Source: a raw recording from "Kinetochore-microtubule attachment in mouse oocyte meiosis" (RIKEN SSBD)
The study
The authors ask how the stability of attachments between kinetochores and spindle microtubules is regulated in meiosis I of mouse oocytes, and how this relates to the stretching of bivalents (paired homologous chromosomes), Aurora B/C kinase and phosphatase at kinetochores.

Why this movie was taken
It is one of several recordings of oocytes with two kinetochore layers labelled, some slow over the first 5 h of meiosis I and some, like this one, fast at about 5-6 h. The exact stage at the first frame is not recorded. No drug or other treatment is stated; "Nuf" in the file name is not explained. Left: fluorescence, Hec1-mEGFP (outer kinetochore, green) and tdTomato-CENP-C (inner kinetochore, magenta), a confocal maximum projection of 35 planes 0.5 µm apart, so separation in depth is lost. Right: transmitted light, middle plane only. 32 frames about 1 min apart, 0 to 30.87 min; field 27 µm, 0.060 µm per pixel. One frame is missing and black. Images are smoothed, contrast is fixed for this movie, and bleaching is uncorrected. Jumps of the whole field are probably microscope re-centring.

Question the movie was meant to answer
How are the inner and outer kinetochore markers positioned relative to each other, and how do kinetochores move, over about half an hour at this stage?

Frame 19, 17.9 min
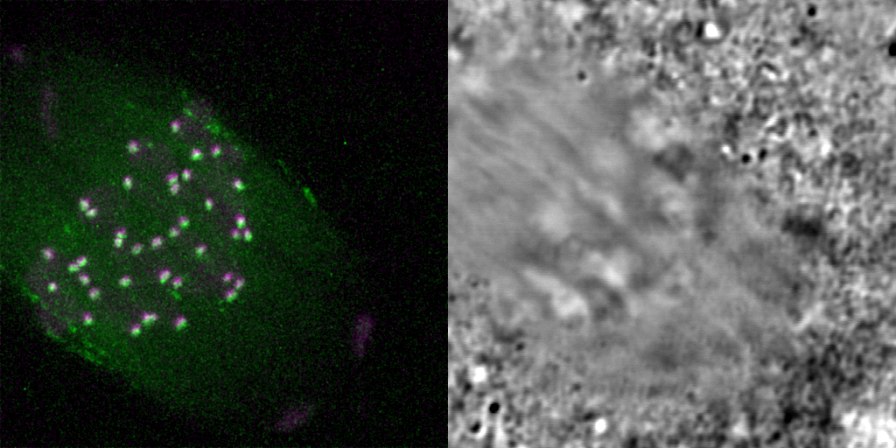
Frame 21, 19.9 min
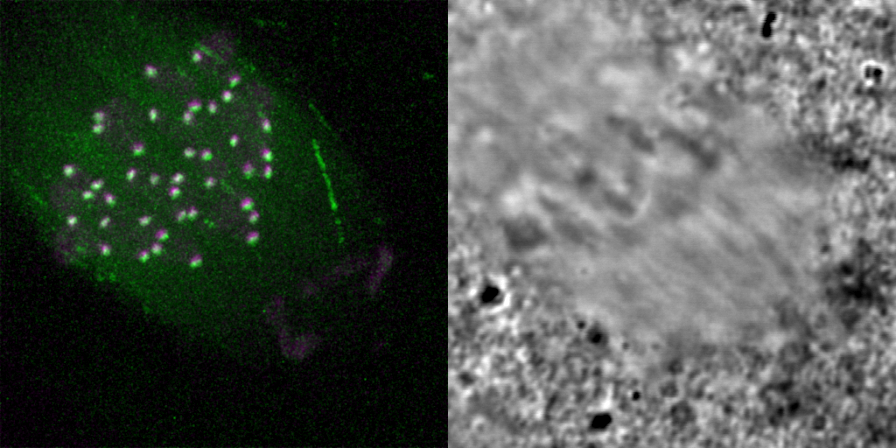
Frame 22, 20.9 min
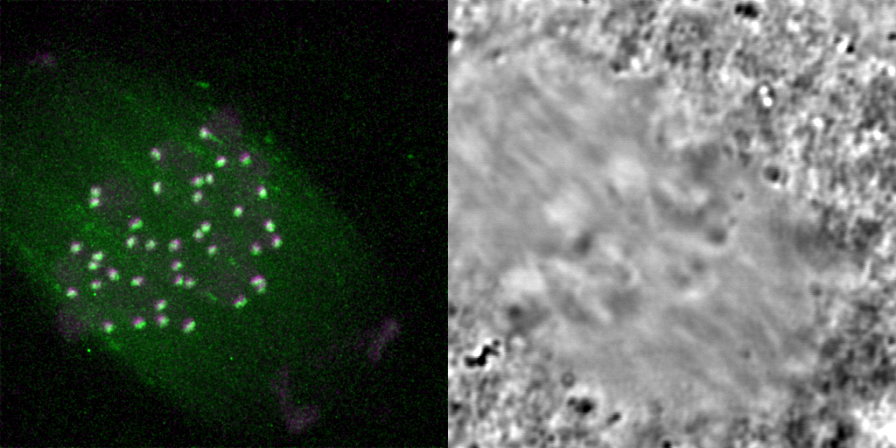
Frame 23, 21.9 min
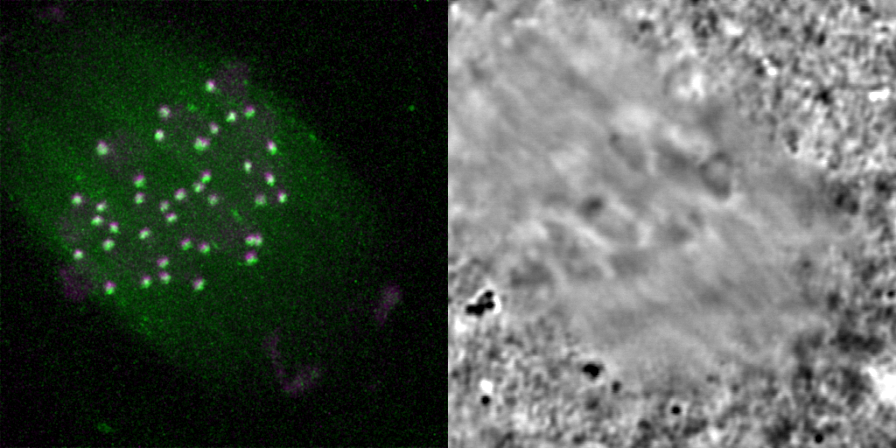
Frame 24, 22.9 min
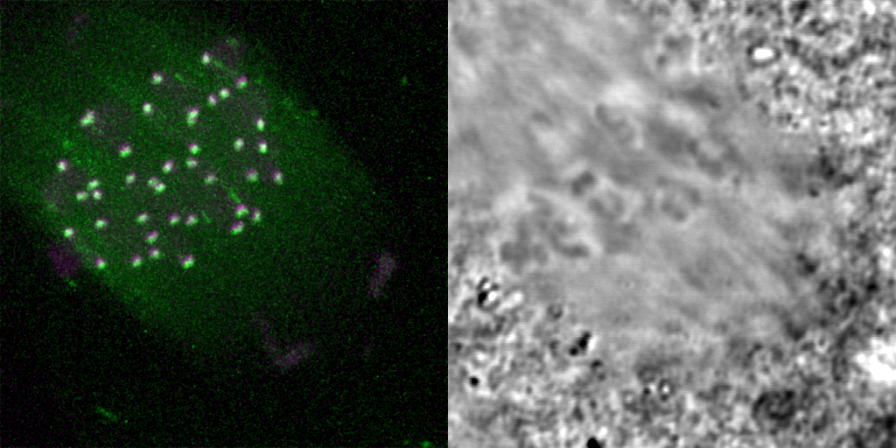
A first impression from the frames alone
Hec1 assembles on free, bent and branched fibres in the cytoplasm that come and go within about a minute. Seen: a Hec1 fibre about 6 µm long beside one flank at 19.9 min is gone at 20.9 min. Rods at several angles appear at 24.9 min, a branched cluster at 26.9 min, and straight and curved rods at 27.9 min. Earlier cases include a rod at 4 min, an oblique streak at 12.9 min and a fibre over 6 µm at 16.9 min. Known: the Ndc80 complex binds microtubule lattice. Inference: surplus tagged Hec1 decorates, and perhaps stabilises or bundles, non-spindle microtubules that appear and vanish quickly; the branching could mean bundles meeting or microtubule nucleation on existing bundles. Depth change is the main rival. The background does not mention this pool.

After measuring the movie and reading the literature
Kinetochore protein Hec1 labels fibres outside the spindle
In all six recordings examined of mouse eggs expressing a fluorescent version of the kinetochore protein Hec1, the protein also lights up fibres outside the spindle, and in the three long recordings these fibres become scarce over about five hours, so the short rods seen late are probably remnants of an earlier network.

Two tests that would settle this, a tubulin image and unprojected stacks, are not available. What follows separates what is seen from what is inferred.

Seen: Hec1-mEGFP, a marker of the outer kinetochore, also labels thin rods and bent fibres outside the spindle. They are present at the first reader's frames and not in the CENP-C channel. I counted 28 in 15 of 31 frames, up to 6.5 um long. All 5 other movies opened show such fibres, probably from four or five oocytes in total.

The slow movies change the meaning. In the two viewed in both channels, Hec1 already forms a dense network with foci while the nucleolus is still visible, and later fibres lie mostly outside the chromosome region. In a ring 12-16 um from the chromosomes the bright fraction was 8.7, 12.4 and 7.9% at 136-195 min and 0.2, 0.5 and 0.7% in the last frame (3 of 3 movies). The decline is late and not monotonic; one movie begins at only 2.2%. Bleaching is unlikely to be the sole cause in two movies, where central green signal rises, but may contribute in the third, where it falls. The late rods are most simply remnants, although none was followed from the early network.

The timing claim is half right. Of 78 linked tracks in three 1-min movies, 44 occur in one frame and 11 span at least five, the longest about 17. Only 8 of the 44 touch the field edge, so lateral exit is minor. The projection could still have produced sudden appearances, apparent shortening and apparent branching, because fibres can cross or leave the 17 um depth. It could not have produced the fibres themselves.

Inferred: surplus Hec1, probably with co-expressed Nuf2, coats microtubule bundles. Lattice binding by Ndc80 is known (PMC7054225). Filaments of Hec1-Nuf2 alone are not excluded, and stabilisation or bundling is untested. Kinase control near chromosomes could explain the clear spindle region (lead from PMC10041653), but fibres within and along the spindle in frames 1-17 and a brightness ratio of only 1.4-2.4 speak against a strong version.

The abstract does not mention the fibres; the paper and Figure S2 could not be read. The nearest paper opened, PMC3659288, already reports Hec1 mostly outside the nucleus before breakdown. Left as new are the fibre form after breakdown and its later scarcity. This is a real, repeated expression pattern with a probably ordinary mechanism, useful mainly as a caution about tagged Hec1.

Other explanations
1. Depth change, rotation or movement of longer-lived fibres explains much of the sudden appearance: likely contributes (about 60%). For: 11 of 78 tracks span at least 5 frames; shallow volume and field recentring. Against: only 8 of 44 single-frame tracks touch the field edge, so lateral exit is minor; passage through the top or bottom is untested.
2. Rapid real assembly and disassembly: possible for a share of rods (about 40%). For: 44 of 78 tracks are single-frame, and objects of 5-6.5 um vanish between frames. Against: not separable from depth change; detection threshold breaks faint tracks.
3. Filaments of excess Hec1-Nuf2 without tubulin: about 10-15%. For: bright, stiff rods and probable overexpression. Against: network with foci around the nucleus resembles microtubules. Not tested.
4. Hec1 binding reduced near chromosomes or on the spindle by Aurora kinases: about 20%. For: fibres lie mostly outside the chromosome region in the 0-5 h movies; NDC80 is phosphorylated by Aurora A-TPX2 at attached kinetochores in human cells (PMC10041653). Against: resolved fibres occur in and along the spindle in frames 1-17 of main; rod brightness is only 1.4-2.4 times spindle haze; radial fractions are not consistently lowest at the centre (L21 at 98 min: 4.8, 2.3, 3.1, 7.0%, a check, centre raised by kinetochores). No kinase was perturbed.
5. Bleed-through, dirt or hot pixels: under 2% (red blank at rods in main; present in 6 of 6 movies).

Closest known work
Nearest, opened in passages: PMC3659288. At the germinal vesicle stage in mouse oocytes most Hec1 lies outside the nucleus with cyclin B2 and becomes punctate at kinetochores after breakdown. Same: extranuclear Hec1 before breakdown. Left as new: fibre-shaped tagged Hec1 that remains outside the spindle after breakdown and becomes scarce by about 5 h. Its Figure S5A was not seen, so fibres there are not excluded.
PMC7054225 (opened, passages): review; Ndc80 binds microtubule lattice cooperatively, weakened by Aurora phosphorylation. Same mechanism; oocyte cytoplasm not described in passages read.
PMC7253481 (opened, passages) and PMC12214816 (opened, passages): Ndc80/Nuf2 constructs expressed in mouse oocytes; no cytoplasmic fibres in passages read.
PMC10041653 (opened, passages): Aurora A-TPX2 phosphorylates NDC80 in human cells; a lead for rival 4 only.
PMC6436928 (not opened, abstract only): KMN network in microtubule-rich dendrites of C. elegans; different cell, endogenous function.

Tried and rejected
Bleed-through (red blank at rods). A one-minute lifetime for all rods (11 of 78 tracks span at least 5 frames). Lateral exit as the main cause of single-frame tracks (8 of 44 at the field edge). A steady fall from time zero in all long movies (L22 peaks at 176 min). A large brightness excess over the spindle (only 1.4-2.4 times). Shrinkage of a rod in L26 frames 1-8 as evidence of disassembly (it begins near the field edge and tilt could do it; withdrawn). The first whole-frame detector mixed kinetochores and spindle fibres with cytoplasmic rods, its output was cut off, and it was not used for counts. PMC5051731 gave no match for cytoplasmic microtubules. One search was refused at the limit.

